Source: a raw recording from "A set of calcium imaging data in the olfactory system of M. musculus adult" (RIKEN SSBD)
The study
In vivo two-photon imaging of sensory neuron cell bodies, their axon terminals in olfactory bulb glomeruli, and mitral/tufted cells, comparing activity during nasal airflow (natural breathing, artificial sniffing or continuous flow) and during odors at several dilutions.

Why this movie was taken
It is one of many odor trials, not chosen for what it shows. A tracheotomized adult mouse is given octylamine 1:100 (read from the file label) for 12 s, with artificial sniffing at one cycle per 0.6 s (inferred). The signal is GCaMP3 in mitral/tufted cells, probably their dendrites in glomeruli (inferred). Stimulus times were not recorded; onset at about 55 s is inferred from sampled trials of the series, which would put the end near 67 s. Both panels show the same 362 x 24 µm strip. Top: gray fluorescence. Bottom: dF/F against the mean of 48-53 s (black no change, red +30%, yellow +80%, white +150% or more, blue -25%, cyan -50%), blurred, detector offset not subtracted. 289 frames, 0.097 s apart, each the mean of 3 scans, cover 48.0-75.8 s of an 81 s recording. Motion and bleaching are uncorrected, so shifts can mimic signal changes.

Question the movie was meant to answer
Does fluorescence in this strip change around the odor period, where and when, and does any change follow the sniff cycle?

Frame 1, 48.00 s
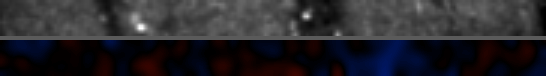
Mitral and tufted cells, the output neurons of the olfactory bulb, are near their pre-odor baseline here. Each sends a primary dendrite into a single glomerulus, where its tuft receives glutamate from sensory axons that share one odorant receptor. Periglomerular and other local interneurons shape that input by inhibition. Spikes and synaptic drive let calcium into the dendrites, and GCaMP3 brightens, lagging and smoothing the electrical activity. The strip shows three stretches of diffuse fluorescence, roughly 70-125 µm long and so of glomerular size, probably dendritic neuropil. The dark gaps between them may be vessels or unlabelled periglomerular tissue, and the few bright spots in or beside the gaps could be labelled somata or dendrites cut in cross-section.

Artificial sniffing should already be drawing air over the epithelium, and in other work airflow alone can drive some glomeruli. Octylamine, an amine, will test which glomeruli receive extra drive and whether others are suppressed. For now no stretch stands out as active: small rises and dips are scattered across it, with a broader shallow dip from the second gap into the neuropil beside it. One frame cannot separate sniff phase, inhibition, motion and noise, and this frame belongs to the reference period.

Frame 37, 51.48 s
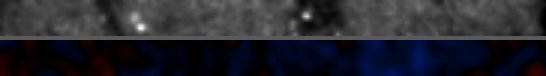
The mitral and tufted cells stay near their pre-odor baseline, but the tufts nearest the wide gap already carry a weak calcium rhythm. In the half of the third stretch beside that gap, GCaMP3 swings between about 6% below and 9% above its mean. Its clearest highs, near 48.3, 49.4 and 51.2 s, lie two and three 0.6 s sniffs apart, with fainter cycles between and a slow sag from about 50.3 s.

Artificial inhalation probably excites the sensory neurons feeding these tufts without any odor. In other work, odor-free sniffing locks sensory neurons and tufted cells to its rhythm, partly through mechanosensation (PMC7378796). GCaMP3 smooths each volley, so the electrical modulation is probably deeper.

The other half of the third stretch and the first two stretches stay within about 5% of baseline without a comparable rhythm, so movement shared by the whole strip is an unlikely cause. Sniff-linked movement confined to this part cannot yet be excluded. No stretch builds a sustained rise.

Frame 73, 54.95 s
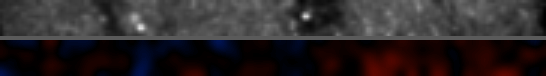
The mitral and tufted cells remain close to baseline up to the inferred odor onset, and the tufts beside the wide gap keep their weak sniff rhythm. Their GCaMP3 peaks near 51.86, 52.44, 53.60, 54.27 and 54.85 s, at one sniff or two sniffs apart, between lows about 3-6% below the mean. The rise of roughly 5-9% around 54.9 s is the latest of these peaks, as airflow-driven input would give, and not yet evidence of octylamine drive.

The far half of the third stretch has no such regular cycle. It shows one isolated rise of about 8% near 52.1 s, gone within half a second, perhaps a spontaneous or airflow-triggered burst. Because the two halves differ in rhythm and a faint dark cleft lies between them, they may be the tufts of two glomeruli with separate sensory input. Local focus shifts could also split them.

The second stretch drifts up by about 5% around 52.9 s and the first by a similar amount near 53.9 s, too little and too brief to call responses.

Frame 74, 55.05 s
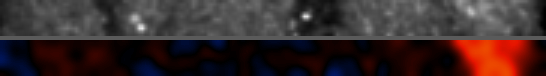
The tufts of one glomerulus have abruptly been driven. Within a single 0.1 s step, GCaMP3 in the far half of the third stretch jumps from near baseline to roughly 30-45% above it, across about 50 µm, while the rest of the strip stays at its usual flicker. The raw fluorescence brightens there too and the bright spots elsewhere hold position, so tissue movement is an unlikely cause.

The timing fits the inferred odor onset. Probably octylamine has reached sensory neurons sharing a suitable receptor, and their glutamate release has depolarized these mitral/tufted dendrites nearly together, opening calcium channels. GCaMP3 blurs fast events, so such a steep rise suggests a synchronous burst. One frame cannot show whether it will last or follow the sniff.

The active border lies near the faint cleft, strengthening the two-glomeruli reading. The near half loses its 54.95 s gain, so that rise was not the start of this response.

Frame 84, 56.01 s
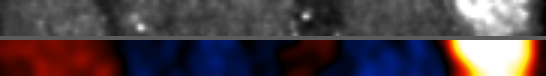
The tufts of the far glomerulus are now strongly and persistently driven. Their GCaMP3 averages about 120% above baseline by 55.24 s, near 150% or more at the core, and a mottled mesh of probable dendritic branches stands out within a fixed border. Together with the opposite behaviour next door, this strongly favours two glomeruli in that stretch. The signal eases around 55.6 s and recovers by 56.01 s, one sniff after its 55.43 s high, as inhalation-timed input on a plateau sustained by slow GCaMP3 decay would do.

The near neighbour falls to about 7-8% below baseline and loses its sniff rhythm: no peak appears near 55.4 or 56.0 s. The far plateau still ripples, so sniffing continues, and a focus shift would not remove a rhythm while sparing the tissue's resting brightness. Octylamine has therefore probably shut off ongoing drive here, through recruited interneurons or by suppressing its sensory input. The same dip recurs in repeat trials of this field.

The second stretch sinks by only about 3-5%. The first brightens from about 55.5 s to 10-15%, suggesting later recruitment.

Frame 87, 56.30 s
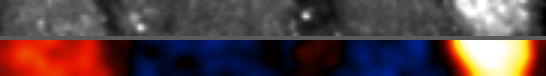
The tufts of the first stretch are now clearly recruited as a second responding glomerulus. Their GCaMP3 climbs from about 14% above baseline to roughly 25-40%, mostly between 56.01 and 56.20 s, then rises more slowly. The rise fills the visible neuropil and fades at the first gap, and the second stretch stays slightly below baseline, so a strip-wide focus shift explains it poorly.

This response is weaker and about a second later than the far glomerulus's. Its sensory neurons may bind octylamine less well, needing odor to build up over successive sniffs, or early inhibition may have held these tufts back. The step comes just as the far glomerulus passes its 56.01 s high, so one inhalation could have driven both with different delays, but that is a guess.

The far glomerulus stays strongly active; its shallow easing by 56.30 s falls about where the next sniff trough is due. Its near neighbour remains about 7% low without its sniff rhythm, so lasting inhibition or lost airflow drive still fits.

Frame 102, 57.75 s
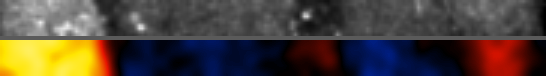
The two responding glomeruli now diverge: the far one loses its calcium while the first gains it. The far tufts reach a third sniff-spaced high near 56.49 s, then from about 56.6 s fall smoothly to roughly 60-70% by 57.07 s and 15-25% by 57.75 s, halving about every 0.35 s. That is a few times slower than purified GCaMP3 releases calcium at body temperature (PMC4630588), but dendritic calcium must clear too, so their drive probably largely stopped. Sensory adaptation, depolarization block of strongly driven sensory neurons, or inhibition of their terminals or the tufts could be responsible.

The first glomerulus rises to about 85% by 57.3 s and 80-90% at 57.75 s, arguing against odor loss, bleaching or a strip-wide focus shift. It climbs fastest near 56.1, 56.7, 57.2 and 57.75 s, about one sniff apart, so successive inhalations probably add volleys of glutamate. The far decay shows no sniff ripple.

The weak dips between them outlast the far response, and the near neighbour's rhythm is still missing. That glomerulus alone therefore probably does not sustain the suppression; inhibition from elsewhere, or suppressed sensory input, remains possible.

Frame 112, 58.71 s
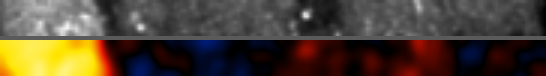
The far glomerulus finishes its calcium recovery while its near neighbour switches from suppression to weak activity. GCaMP3 in the far tufts falls from about 15-25% above baseline to near zero by 58.7-58.8 s, with no sniff-timed rebound, so effective drive has not visibly returned although the odor is presumably still on.

The near neighbour stays about 3-8% low until 58.2 s, then rises by 58.42 s to about 9% above baseline on average and 15-25% in its brightest patches, partly along a thin bright process and a few small spots that also brighten in the raw fluorescence. It holds at about 6% at 58.71 s. Some dendrites there may be released from inhibition or receive late input, though a local focus shift could bring fine processes into view. Its dip ended as the far signal cleared, so my doubt about inhibition from that glomerulus now applies mainly to the second stretch, which remains slightly low.

The first glomerulus holds about 85-97%. Highs near 57.94 and 58.62 s, about one sniff apart, ride on this plateau as a shallow ripple, so its drive is probably still renewed at each inhalation and smoothed by GCaMP3.

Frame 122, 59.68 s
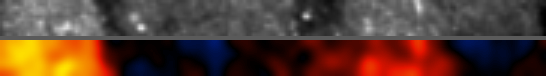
The near neighbour is turning from patchy activity into a probable third, weak and late responding glomerulus, and its sniff rhythm is back. GCaMP3 in its tufts steps up to about 16% above baseline at 59.10 s, relaxes to 9% by 59.39 s, then rises by 59.68 s to an average near 22%, about 15-30% across the tufts. It now fills neuropil between the small spots and stops at the cleft. Those rises, with the one near 58.45 s, are each about one 0.6 s sniff apart, so each inhalation probably adds a pulse of sensory glutamate to a climbing base.

The first glomerulus leaves its plateau, sagging from about 90% to roughly 50-75%. This is much slower than the far glomerulus's fall, suggesting that drive is weakening, through adaptation or growing inhibition, rather than stopping.

The far tufts stay quiet and dip by about 2-3% beside the cleft, perhaps through inhibition linked to their newly active neighbour. The second stretch remains near or just below baseline, without its own response.

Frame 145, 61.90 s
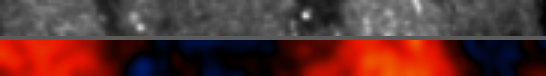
The near neighbour is now clearly a third responding glomerulus, and its drive grows in sniff-timed pulses while the first glomerulus's fades. GCaMP3 in its tufts dips to about 11% above baseline at 60.07 s, reaches about 22% near 60.4 s and 41% at 60.93 s, falls back to 20% by 61.2 s, then regains about 30% at 61.5 s and 35% at 61.90 s, with the neuropil brightening in the raw fluorescence too. The highs keep close to the 0.6 s sniff, so each inhalation probably brings a separate volley of sensory glutamate, partly cleared before the next. The rising base may reflect odor building up in the epithelium or fading inhibition.

The first tufts decline from about 65% to 30%, far slower than GCaMP3 clearance, with a shallower ripple at the same period, so each volley is probably weakening through adaptation or inhibition. The opposite trends argue against bleaching or simple odor loss.

The far tufts stay slightly low, but their dip does not deepen as the neighbour strengthens, weakening my suggested inhibitory link. The second stretch remains near baseline.

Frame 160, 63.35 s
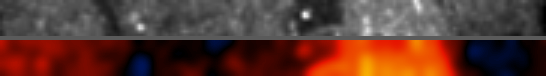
The near neighbour's drive is clearly pulsed, while the first glomerulus keeps losing its own. GCaMP3 in the near neighbour's tufts reaches about 50% above baseline at 62.09 s, falls to about 27-30% by 62.4-62.5 s, makes a smaller high near 39% at 62.77 s, then climbs from 30% to about 47% between 63.06 and 63.35 s. The highs are about one sniff apart and unequal, as inhalation-timed glutamate release of varying strength could produce. The first fall, from 50% to 30% in 0.3 s, matches the rate at which the far glomerulus cleared its calcium, so drive probably pauses almost fully between inhalations.

The first tufts fade from about 30% to 15-20%, with a brief recovery to 31% near 62.67 s. Both glomeruli dip at 62.38 s, as shared sniff timing would give, but their opposite trends by 63.35 s show that drive still differs between them, probably through separate receptor input, adaptation and inhibition.

The far tufts stay slightly low and the second stretch within about 5% of baseline, without a response.

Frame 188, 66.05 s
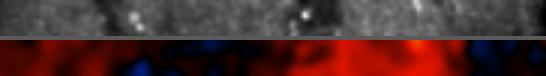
The near neighbour's tufts remain driven, once per sniff. GCaMP3 there peaks at 63.35, 63.93, 64.51, 65.09 and 65.66 s, at about 43-55% above baseline, and falls to about 24-35% between. Each inhalation probably brings a volley of sensory glutamate, and GCaMP3 clears a third or so of the signal before the next. The lows sink towards 24% at 66.05 s, so the base of the response eases slightly, perhaps through adaptation; that low is a sniff trough and precedes the inferred odor end, so it is not an offset response.

The second stretch carries a much smaller rhythm, swinging between about -1% and 7%, that trails the near neighbour's by roughly 0.1 s. Lateral movement at the sniff period is below about 0.1 µm and the two rhythms differ in timing, so weak sniff-driven input fits better than a shared shift.

The first tufts hold near 12-19%, with a shallow ripple, until about 65.2 s, then sink to roughly 10%, as their drive continues to wane. The far tufts stay slightly low.

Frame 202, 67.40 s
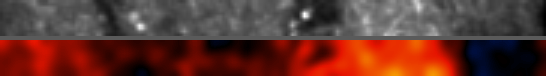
The near neighbour's tufts keep following single sniffs, and two other stretches change around the inferred odor end. GCaMP3 in the near neighbour rises from about 24% above baseline to 44% at 66.34 s, falls to 23% by 66.7 s, reaches 45% at 66.92 s, drops to 27% at 67.21 s and is climbing through about 40% at 67.40 s. Each inhalation probably triggers a volley of sensory glutamate, only partly cleared by the next.

The second stretch, within 5% of baseline until 67.0 s, steps to about 10% by 67.2 s and holds. The first tufts reverse their decline, from about 9% at 67.1 s to 19% at 67.40 s, more than their earlier ripple. The same step and reversal recur between about 67 and 68 s in repeat trials of this field, so drift or focus is unlikely. Octylamine leaving the epithelium probably changes the drive here, perhaps by ending inhibition of the second stretch; odor-offset responses are known in the bulb (PMC13066794).

The near neighbour shows no offset decline yet, perhaps because odor lingers there. The far tufts stay slightly low.

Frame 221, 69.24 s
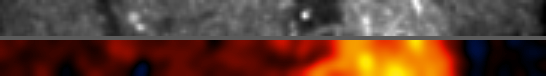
The near neighbour's tufts are driven harder after the inferred odor end, while the first glomerulus resumes losing its drive. GCaMP3 in the near neighbour peaks at 67.60, 68.08, 68.75 and, close to the next peak, 69.24 s, rising from about 52% to 61% above baseline. Its lows between sniffs lift from 27% to 44%, so volleys stay distinct while their base grows. Lingering octylamine, or release from odor-driven inhibition, could explain the growth.

The second stretch rises further, to about 16% near 68.0 s, and keeps about 10-16%. Its small rhythm has also shifted: highs near 68.4 and 69.0 s now fall in the near neighbour's troughs, whereas before about 67 s they trailed its peaks by about 0.1 s. This shift recurs in repeat trials. Odor may have driven these tufts at a different sniff phase from airflow, so losing it would return them to airflow timing; that is a guess, but it supports an odor end near 67 s.

The first tufts fade from about 19% to 6%, so their rise around 67.4-67.6 s was transient. The far tufts remain slightly low.

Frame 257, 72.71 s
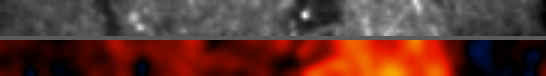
The near neighbour's tufts hold a steady, strongly pulsed drive about five seconds after the inferred odor end. GCaMP3 there peaks every 0.6 s at about 57-65% above baseline and falls to about 39-42% between, with no downward trend; the 41% at 72.71 s is one of these troughs. Each inhalation therefore still brings a volley of similar size. Slow octylamine clearance from the mucosa could sustain it, or lasting excitability of the glomerulus that amplifies the airflow rhythm these tufts already showed before odor. The baseline rhythm was several times smaller, so something has added to it.

The second stretch stays about 7-18% above baseline, highest near 71.4 s, and its small rhythm keeps peaking while the near neighbour is low. It is now a weak but sustained activity, possibly disinhibition after the odor.

The first tufts are essentially back at baseline, within about 3-8%. The far tufts average close to zero from about 70 s, with only a small low patch beside the cleft, which slow drift of less than 1 µm could produce.

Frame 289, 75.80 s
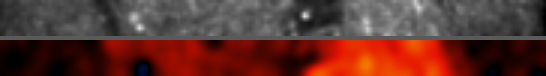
The near neighbour's tufts keep being driven once per sniff to the end of the clip, almost 9 s after the inferred odor end, but the response has begun to ease. Its GCaMP3 peaks slip from about 60-62% above baseline at 72.9-73.6 s to 55% at 74.7-75.4 s, and the lows from about 39% to 30%, with 37% at 75.80 s as the next rise begins. The swing stays as large while the base falls, so each volley remains strong and the slower background excitation or odor supply is probably what wanes.

The second stretch wavers between about 9% and 18%. Its highs, near 73.3, 73.9, 74.4, 75.0 and 75.6 s, coincide with the near neighbour's troughs. That regular opposition makes shared movement unlikely and fits tufts driven at another phase of the sniff, by their own airflow-sensitive input or by inhibition alternating with their neighbour's activity.

The first tufts stay near baseline. The far tufts are 1-2% above it, which argues against bleaching as a cause of their earlier slight dip and fits slow focus drift or fading inhibition better.

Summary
Sensory axons sharing one odorant receptor excite mitral/tufted dendrites within a glomerulus, while local interneurons restrain them. GCaMP3 reports the resulting calcium, smoothed over time. Before odor, the far glomerulus's near neighbour already carried a weak 0.6 s rhythm, probably airflow-driven. At 55.05 s the far glomerulus jumped, averaging about 120% above baseline by 55.24 s. It held about 115-135%, rippling once per sniff, until 56.6 s, then fell with a 0.35 s half-time to near zero by 58.8 s, although odor presumably continued. Meanwhile the near neighbour dipped about 7% and lost its rhythm until about 58.2 s. The first glomerulus rose in sniff-spaced steps from about 56.0 s, held 85-97% from about 57.8 to 58.7 s, then faded to near baseline by about 70 s. The near neighbour responded from 58.4 s in growing sniff-timed pulses, swinging between about 40% and 65% at 69-72.7 s, and between 30% and 55% at the end. Around 67.1 s the second stretch stepped up to 10-16% and the first glomerulus rose briefly. One odor thus probably drove three glomeruli with different delays and durations, through differing receptor input, adaptation and inhibition.

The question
Yes, fluorescence changes around the odor period: the far glomerulus from 55.05 s (strong at 56.01 s), the first from about 56 s (high at 57.75 s), the near neighbour from 58.4 s to the end (61.90, 75.80 s), and the second stretch weakly from 67.1 s. Separate borders, opposite trends and a similar order in three repeat trials argue against movement or bleaching. Onset and the changes near 67 s fit a 12 s odor pulse, but without recorded stimulus times or a blank trial, odor causation remains inferred. Sniff following is clear in the near neighbour, at a period of 0.60 s from before odor to the end except while suppressed. It is weaker in the first glomerulus, on the far plateau and in the second stretch. Lateral movement at that period is about 0.1 µm or less, and the rhythms differ in phase, so movement is a poor explanation.

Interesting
1. The far glomerulus's calcium collapsed within about 2 s while odor presumably continued, as it did in three repeat trials. Sensory adaptation, depolarization block or inhibition could end its drive. I am confident of the fall, not its cause. Imaging sensory terminals and mitral/tufted dendrites together across dilutions, then blocking GABA receptors, could separate these.

2. The near neighbour responded late, and its sniff-timed pulses stayed far larger than before odor almost 9 s after the inferred odor end. Slow odor clearance, or lasting excitability that amplifies airflow input, could explain this. I am confident it persisted, and fairly confident it outlasted the odor, because the second stretch and first glomerulus changed together near 67 s. Measuring odor concentration and airflow, and varying pulse length and sniff rate, would test this.

3. Odor first silenced the near neighbour's airflow rhythm, for about 3 s, before exciting it. I am confident of the suppression, because the rhythm vanished while other glomeruli still rippled, and the dip recurred in repeats. Whether it is lateral inhibition from the far glomerulus, inhibition within its own glomerulus or suppressed sensory input is open. Activating the far glomerulus alone optically, with and without GABA blockers, and imaging the sensory terminals, would test it.

